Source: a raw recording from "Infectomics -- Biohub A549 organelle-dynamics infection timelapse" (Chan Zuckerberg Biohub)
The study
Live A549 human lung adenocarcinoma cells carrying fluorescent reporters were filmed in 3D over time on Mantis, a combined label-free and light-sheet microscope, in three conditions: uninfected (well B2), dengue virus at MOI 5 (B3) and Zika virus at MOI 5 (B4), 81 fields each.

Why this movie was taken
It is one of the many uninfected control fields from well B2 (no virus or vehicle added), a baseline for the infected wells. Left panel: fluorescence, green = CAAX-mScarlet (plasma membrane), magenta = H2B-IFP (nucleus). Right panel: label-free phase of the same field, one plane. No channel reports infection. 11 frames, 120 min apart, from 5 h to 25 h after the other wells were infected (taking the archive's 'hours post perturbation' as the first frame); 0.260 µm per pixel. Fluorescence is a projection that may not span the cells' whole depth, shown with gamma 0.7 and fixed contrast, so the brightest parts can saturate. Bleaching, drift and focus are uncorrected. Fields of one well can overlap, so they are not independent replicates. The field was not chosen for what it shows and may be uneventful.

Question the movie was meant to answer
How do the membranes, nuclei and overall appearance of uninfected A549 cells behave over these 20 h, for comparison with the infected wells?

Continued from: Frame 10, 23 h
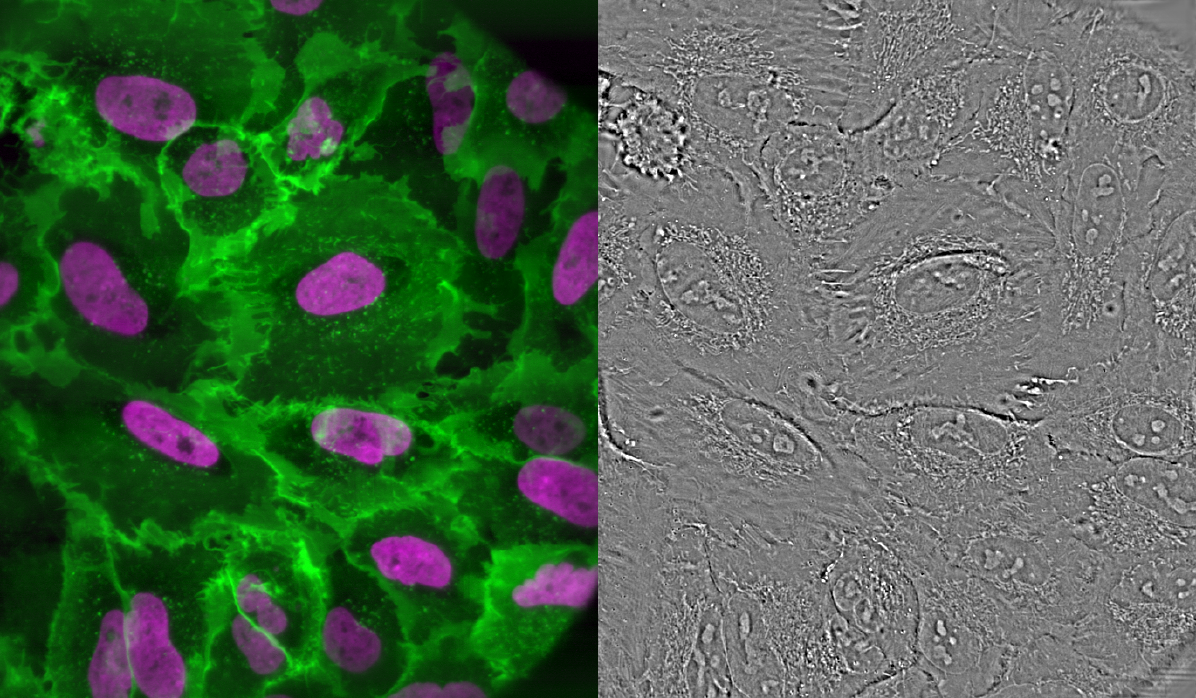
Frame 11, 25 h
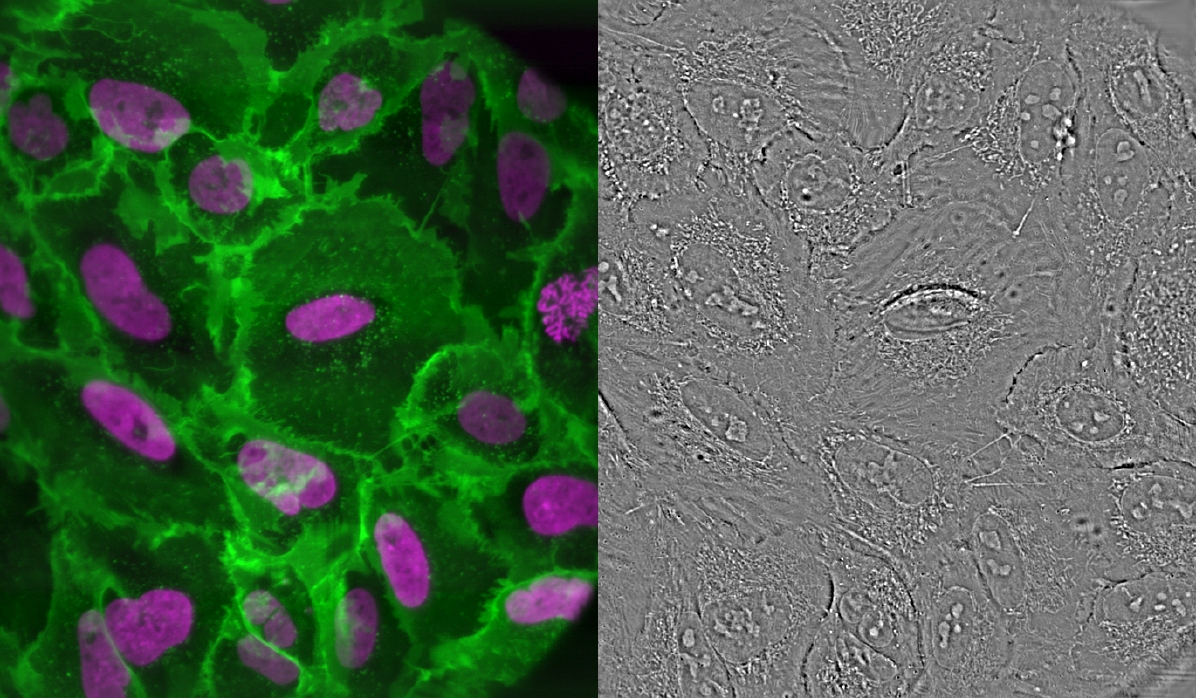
The sheet is still dividing at 25 h, and for the first time a cell has been caught before its chromosomes separate. At the right border, a smooth interphase nucleus has condensed into separate H2B threads within a rounded outline, while its cell remains spread and no clear nucleoli are seen in phase. This fits late prophase or early prometaphase, before full rounding; apoptosis would more typically give smooth, dense clumps.

The knobbly upper-left cell has flattened, and a dim, decondensed nucleus is visible again, about a third smaller than at 21 h, with another sliver at the border. That rules against death and makes mitosis probable, since the daughters above centre also had smaller nuclei than their parent; contraction is not excluded because a second daughter is not clearly in view. In the bottom pair, the CAAX ridge still runs between the cells' nuclei, supporting a new border and completed cytokinesis, and one daughter's chromatin remains split into two touching lobes.

The large central cell has respread its right margin. Below it, a dim-nucleus cell has crawled about 15 µm inward behind a curved, CAAX-rich front, helping close the gap. Uninfected cells thus round, contract and recover here, so those shapes alone would not indicate viral damage.

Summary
Uninfected A549 cells kept a living, unfinished sheet in balance: actin-driven spreading and contraction rearranged it, and division added cells. At 5 h spread interphase cells overlapped around open gaps. Through 15 h they crawled, often tens of micrometres, making and breaking contacts. A cell that contracted by 9 h respread by 11 h, and nuclei changed shape as cells moved. Open gaps shrank several-fold by 15 h although fewer nuclei were in view, so spreading, not division, first filled the sheet.

Division became evident at 17 h. Paired daughters appeared at the lower right, and two knobbly bodies above centre became spread cells with separate nuclei by 19 h. A rounded bottom pair at 21 h flattened by 23 h, with CAAX-rich membrane mostly between the cells' nuclei. Mitosis at the upper right (19 h) and upper left (23 h) is probable but was not seen. Condensed H2B threads at 25 h gave the only direct view of early mitosis. Nuclei in view went from about 19 at 5 h to 16–17 at 13–15 h and about 23 at 25 h, through border crossings and then division.

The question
The movie answers this partly. Membranes ruffled, overlapped, withdrew into retraction fibres and respread (9–11, 15 and 23–25 h). Nuclei were usually smooth or stably notched, with persistent nucleoli in interphase; lobing, compaction and faint H2B accompanied likely divisions (17–23 h). The sheet became fuller, with no confirmed death. Rounding, knobbly edges or a misshapen nucleus therefore cannot by themselves indicate infection; failure to recover, or dense H2B fragments like those seen in one dengue field, would be more informative. One field, 2 h sampling and border crossings prevent reliable rates of division or death, and one lower-left cell's fate is unknown. Nuclear H2B dimmed by about half here, in two other fields of the well and in the dengue field, which points to bleaching or other imaging loss rather than to infection.

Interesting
1. Recognisable divisions appeared in this field only from 17 h, but two other fields of the same well show them earlier, at about 7–9 and 11–13 h. The late start is therefore probably chance in one small field, not synchrony or recovery from plating. Counting divisions across independent wells at 5–10 min intervals, with a FUCCI cell-cycle reporter, would test this.

2. CAAX puncta gathered in nuclear concavities (11–15 h), in one cell on the side toward which it moved. They may be Golgi or recycling endosomes near the centrosome that help polarise migration. The clustering is fairly clear, but organelle identity and function are guesses. Golgi, Rab11 and centrosome markers, with faster tracking, would test whether puncta position predicts direction.

3. In two divisions the sisters' nuclei differed. Above centre one was notched or scalloped and the other smooth from 19 to 23 h; at the bottom one was split into two touching lobes at 23–25 h. Uneven envelope reassembly, chromosome missegregation or pressure from neighbours could explain this. Confidence in the shape difference is moderate to high, but in any cause low. Lamin and centromere reporters in 3D would distinguish these.

